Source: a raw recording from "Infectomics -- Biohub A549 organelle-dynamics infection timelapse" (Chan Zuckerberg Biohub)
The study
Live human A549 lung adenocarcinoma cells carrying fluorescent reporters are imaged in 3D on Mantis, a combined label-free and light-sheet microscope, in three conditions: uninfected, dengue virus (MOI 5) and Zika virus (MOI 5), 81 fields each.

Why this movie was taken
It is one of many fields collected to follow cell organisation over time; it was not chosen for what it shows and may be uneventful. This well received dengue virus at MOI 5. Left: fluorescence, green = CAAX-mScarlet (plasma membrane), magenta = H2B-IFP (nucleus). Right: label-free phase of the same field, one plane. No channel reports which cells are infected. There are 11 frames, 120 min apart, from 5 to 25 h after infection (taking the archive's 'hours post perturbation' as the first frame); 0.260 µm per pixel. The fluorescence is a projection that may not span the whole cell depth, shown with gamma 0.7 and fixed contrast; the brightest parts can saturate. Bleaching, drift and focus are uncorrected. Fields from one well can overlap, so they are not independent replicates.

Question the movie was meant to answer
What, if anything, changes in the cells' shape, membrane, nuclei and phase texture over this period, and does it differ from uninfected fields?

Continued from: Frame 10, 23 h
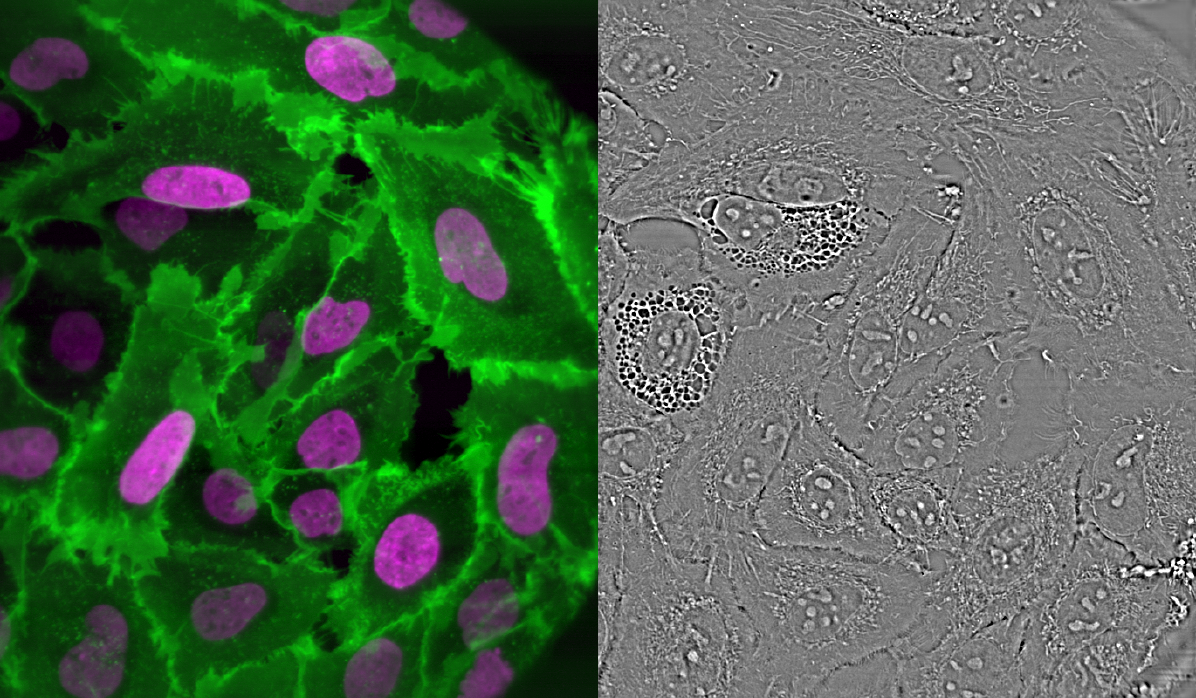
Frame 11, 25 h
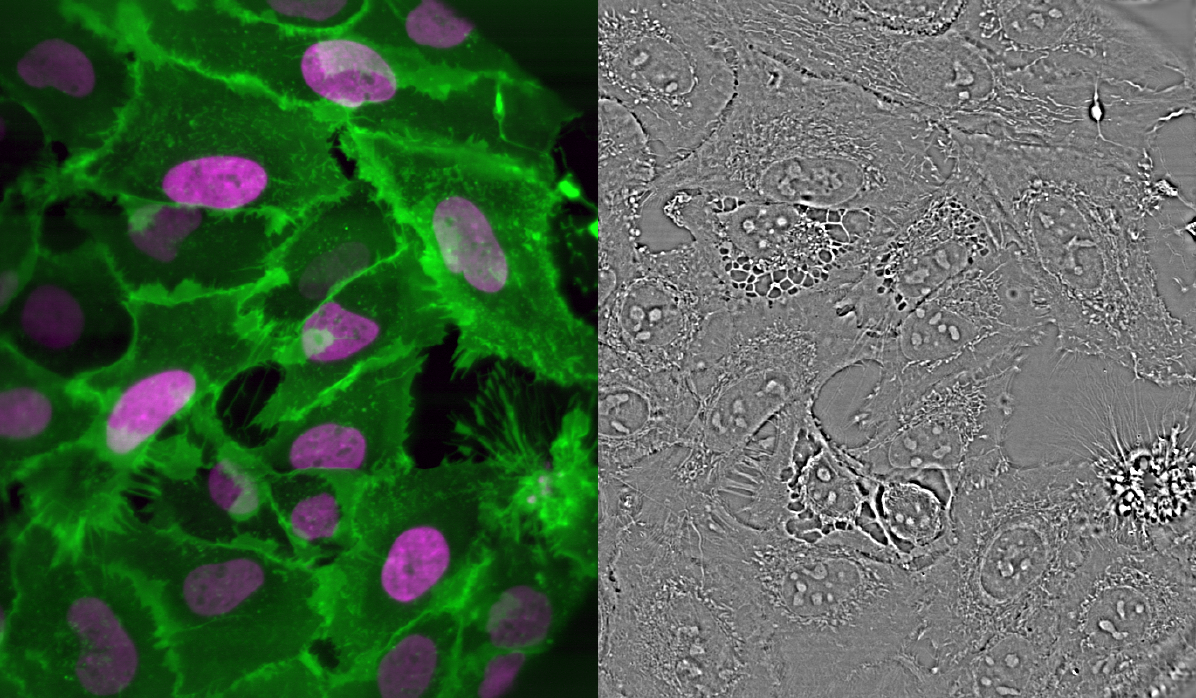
Vacuolation is spreading to more cells while reversing in one. The lower of the two foamy cells has lost its large compartments and regained an ordinary granular ring, its position and nucleus matching. The upper cell remains foamy, with many compartments larger and angular, probably through swelling or fusion. The cell with very faint H2B, whose nucleus has moved about 25 µm, has newly acquired vacuoles. The two compact neighbours, probably the sisters from 13 h, are newly surrounded by large clear compartments within largely unchanged CAAX borders, so they are probably vacuolating rather than retracting. An opening beside them exposes substrate crossed by tethers. Such rapid reversal weakens the case for one-way degeneration and favours transient swelling of ER or endolysosomes.

The cell beside the central gap has collapsed into a thick, granular mass on radiating CAAX-positive retraction fibres. Its kidney-shaped nucleus is gone, leaving specks with about 5% of its former projected H2B. Blebbing death is plausible, but so is division: in uninfected fields, a rounded cell and a blebbing pair each kept only about a fifth of theirs, and flat daughters followed within two hours.

Late dengue stress could contribute, but infection is unmarked and recording ends here.

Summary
These A549 cells behave as a motile, loosely joined epithelium. Each pushes out ruffles and lamellae, meets its neighbours, and loses or rebuilds those contacts within hours. From 5 to 11 h, the central neighbours closed, opened and re-formed their shared border. From 13 to 15 h, cells spread from both sides of the open substrate and narrowed it to a slit. Compact pairs with matching H2B replaced larger cells by 13, 15 and 17 h, probably through divisions missed between frames. The 17 h pairs respread by 19–21 h, largely closing the layer. Nuclei bent and recovered repeatedly without chromatin condensation, as expected from cytoskeletal force or crowding.

The cells changed character late. At 23 h, two weakly H2B-positive cells filled with vacuoles. By 25 h one had apparently recovered and one remained foamy, while a third cell and probably two compact neighbours had acquired vacuoles. One cell beside the gap had collapsed into a granular mass on retraction fibres, while most neighbours stayed spread and attached.

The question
This movie answers it partly. The cells changed shape and CAAX-rich borders throughout (5–21 h), nuclei deformed reversibly, and apparent division made the field more crowded. Phase texture showed only ordinary changes in perinuclear granules until vacuoles appeared at 23–25 h in about five cells; one collapse followed at 25 h. No field-wide loss of adhesion, progressive membrane change or widespread chromatin condensation is visible.

Three uninfected fields from one well show the same remodelling, bent nuclei and division, so those features do not distinguish infection. They show no honeycomb vacuolation from 5 to 25 h. Two other dengue fields from this well lack it too, though both contain blebbing or rounded cells that look to be dying, one of them from early on. The vacuoles therefore differ from the controls seen here, but are not a general feature of this dengue well. Infection is unmarked, and each condition is one well, so a viral cause is not shown. In another study, dengue-infected A549 cells looked much like mock cells at 28 h (PMC3966871).

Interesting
1. The cells vacuolated quickly and perhaps reversibly (23–25 h). The compartments look watery rather than lipid, so swollen ER or endolysosomes are likelier than lipid droplets. Vacuolation is clear in three cells and probable in two; recovery and any viral link are uncertain because identities were matched across two hours. Image every few minutes with ER, LAMP1 and dextran markers, then stain for NS3 or dsRNA and compare with uninfected fields.

2. The vacuolated cells all appear to come from the divisions presumed at 13, 15 and 17 h, including two likely sister pairs. They may share an inherited state, infection or sensitivity after mitosis, or the match may be chance, since other recent daughters stayed normal. Confidence is low. Track lineages at short intervals, and relate time since division, vacuolation and viral antigen across many independent wells.

3. The cell beside the gap lost its visible nucleus as it collapsed at 25 h. This could be death or division: uninfected cells that rounded or blebbed also lost most of their projected H2B, then yielded flat daughters within two hours. The collapse is clear; its cause is not. Use full-depth stacks, later frames, a caspase-3/7 reporter and a membrane-permeability dye.

